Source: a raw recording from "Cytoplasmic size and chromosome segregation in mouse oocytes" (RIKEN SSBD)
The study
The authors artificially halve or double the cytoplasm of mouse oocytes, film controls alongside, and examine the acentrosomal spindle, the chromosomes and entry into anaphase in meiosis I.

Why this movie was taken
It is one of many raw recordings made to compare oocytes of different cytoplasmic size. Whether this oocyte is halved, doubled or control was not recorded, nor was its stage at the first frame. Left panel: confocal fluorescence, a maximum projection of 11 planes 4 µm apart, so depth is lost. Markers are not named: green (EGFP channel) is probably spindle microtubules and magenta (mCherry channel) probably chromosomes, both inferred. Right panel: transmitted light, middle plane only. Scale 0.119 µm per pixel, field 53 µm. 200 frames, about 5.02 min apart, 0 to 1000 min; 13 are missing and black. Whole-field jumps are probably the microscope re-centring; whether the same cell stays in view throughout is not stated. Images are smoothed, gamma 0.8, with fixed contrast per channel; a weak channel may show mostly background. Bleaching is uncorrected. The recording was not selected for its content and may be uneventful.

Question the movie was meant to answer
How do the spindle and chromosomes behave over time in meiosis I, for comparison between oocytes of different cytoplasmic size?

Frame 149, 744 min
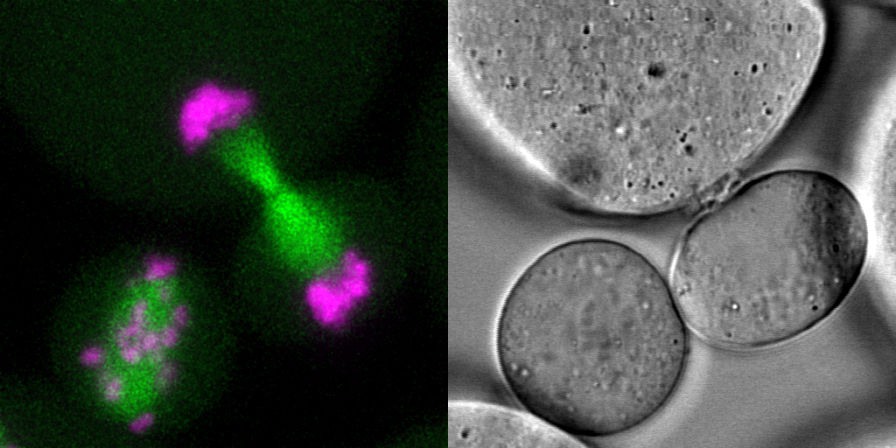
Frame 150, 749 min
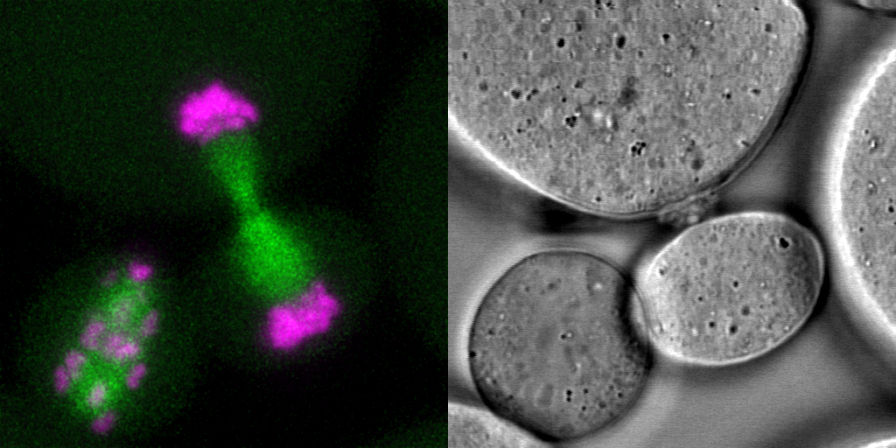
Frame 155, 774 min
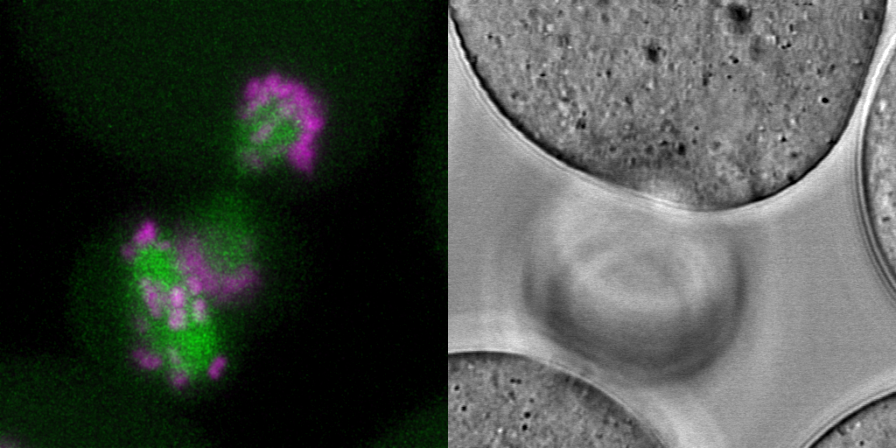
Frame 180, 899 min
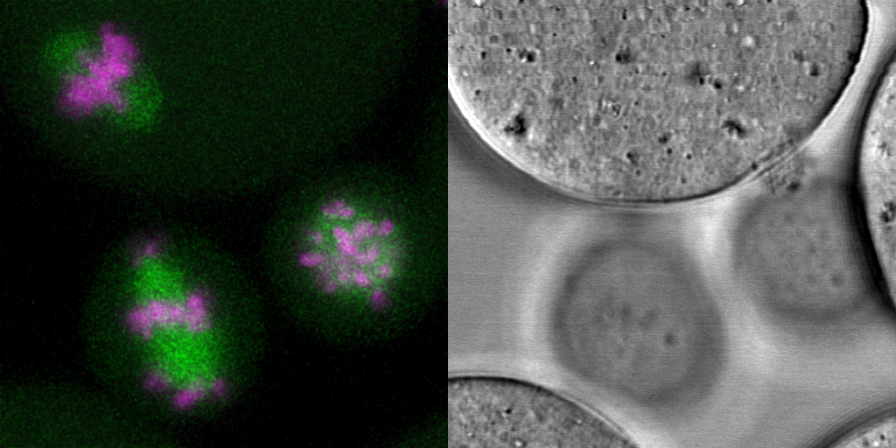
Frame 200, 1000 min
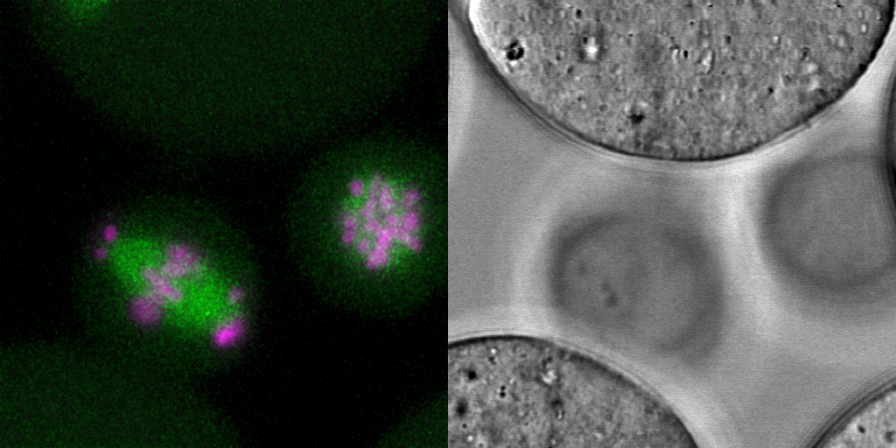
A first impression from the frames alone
A probable polar body builds a longer, brighter spindle than the oocyte's own meiosis II spindle. Seen: in side views at about 884-940 min the spindle in this roughly 20-22 µm cell is about 18-20 µm long including the polar chromosomes. It spans most of the cell and has clearly stronger microtubule-marker signal. The followed oocyte's meiosis II spindle in the same frames is about 15 µm long and dimmer, although that cell is more than twice as wide. Display settings are shared, so the ordering is direct. Established: spindle length usually falls with cytoplasmic volume in embryos and egg extracts. Inference: spindle size here does not follow volume alone. Inherited tubulin or microtubule-associated proteins, lower CDK1 activity, a chromosome set spread along the axis or a different time since anaphase could each explain it. Tilt of the oocyte spindle and imaging depth are the main rivals.

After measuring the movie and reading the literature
Polar body spindle brighter, not securely longer
In this mouse-egg movie a tiny polar body from a neighbouring egg carries a spindle clearly brighter and, in flat projection, about 2 micrometres longer than the filmed egg's own, but when each polar body was compared with its own egg it was clearly brighter in only 2 of 4 pairs and securely longer in none.

The tests that would settle this claim cannot be run here. The movies are maximum projections of planes 4 µm apart, so 3D length, tilt and total intensity are lost, and the oocyte that made the reader's polar body never shows its meiosis II spindle. The reader therefore compared a polar body with somebody else's egg.

Within that limit the brightness is real. In 27 of 27 paired frames the neighbour polar body's spindle has a higher green peak (median 2.3 times) and more green in total (2.7 times), with equal chromosome signal and no green saturation. The green body is also longer in 27 of 27, by about 2 µm. But this is one pair filmed repeatedly, a tilt of about 28 degrees would remove the difference, the oocyte spindle itself measured about 17 µm just after it formed, and the quoted 18-20 µm matches the chromosome spread better than the microtubules.

The better control is a polar body beside its own egg. There are four such pairs. In the main movie the probable own polar body is brighter in 18 of 19 frames but longer in only 3 of 19. In L45 the peak is brighter in 2 of 4 early frames and then in 4 of 4 later, edge-cropped ones. In L30 the peak is brighter in only 1 of 6, and the strong contrast later in that movie is again with a different egg, which removes a repeat I had first counted. In the larger oocyte L10 it is brighter in 1 of 6, and the egg's spindle soon holds about twice as much green. So brightness is clear in 2 of 4 pairs, undecided in one and reversed in one. Greater length is not secure in any: it appears in some early frames while spindles are forming, and as a stretched array in L10's flattened polar body.

The mechanism is untested. A polar body may inherit much of the anaphase spindle and concentrate it in little cytoplasm; in the main movie its telophase share was about 60%. But L10's polar body took the larger share and ended dimmer, and L30's rose about threefold above its half. Different parent oocytes, depth, oocyte dimming and continued marker synthesis all remain possible, and the green label is unnamed, so brightness is not proven microtubule mass.

That mouse spindle size does not simply track volume is published, as is tubulin enrichment on the cortical half-spindle. I found no printed comparison with a polar-body spindle, and could not read the source paper beyond its abstract. What remains is a modest, variable brightness difference in a few cells, not a scaling result.

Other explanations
1) For LENGTH: tilt plus unlike measures (about 60%). A 28-degree tilt hides the 2 µm; the oocyte once measured 16.5-17.1 µm; the probable own polar body is longer in only 3/19 frames. Against: 27/27 frames for the neighbour pair, but one pair with stable orientation. Does not explain brightness.
2) Different oocytes with different marker loads (about 30% as a main contributor to the neighbour contrast). For: the reader's pair are not sisters, and the same mismatch produced L30's apparent repeat. Against: main own polar body 18/19 frames and L45 late frames are sister pairs.
3) Depth loss or scatter through the oocyte (about 15%). Against: equal chromosome signal (0.99x); green per chromosome signal higher in 27/27 and 19/19. For: green and red scatter differently, and frame 162 shows that depth can reverse the order.
4) Bleaching or decline in the oocyte only: contributes (1255 to 913) but the gap already exists early.
5) Lower CDK1 activity or changed composition: untested, no evidence either way (about 10%).
6) Cytoplast or fragment (about 5%): small cells with half the chromosomes are seen arising at anaphase in all four movies; the neighbour's own birth was not tracked without a break.

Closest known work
Nearest: PMC4757572 (opened in passages). Mouse 2-cell blastomeres: spindle length depends on the nuclear-to-cytoplasmic balance, and haploid cells have longer spindles. Same: length does not follow cell volume alone. Differs: mitosis, no polar bodies.
PMC4728387 (opened in passages): meiotic spindle size follows ooplasmic components and not volume; no polar-body spindle in passages read.
PMC6063951 (opened in passages): cortical spindle half has 1.27x more tubulin before polar body extrusion; polar-body spindle not followed in passages read.
PMC7253481 (opened in passages): EGFP-Map4/H2B-mCherry in mouse oocytes, fast meiosis II spindle formation; no polar-body spindle in passages read.
PMC12800424 (opened in passages): DNA-to-cytoplasm ratio in mouse embryos.
Left as new: only a descriptive comparison of marker brightness between a polar-body and an oocyte spindle, in a few cells.

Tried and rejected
L30 was first counted as a repeat; the tracking check showed its late pairs join a polar body to another oocyte, and the sister frames do not show a higher peak (1/6). A first segmentation split the neighbour spindle in two and was replaced. A first telophase split put the waist at the search edge and was replaced. One script printed nothing and was rerun. Pooling the two main polar bodies was rejected. All ten searches found no paper measuring a polar-body spindle against the oocyte's meiosis II spindle.

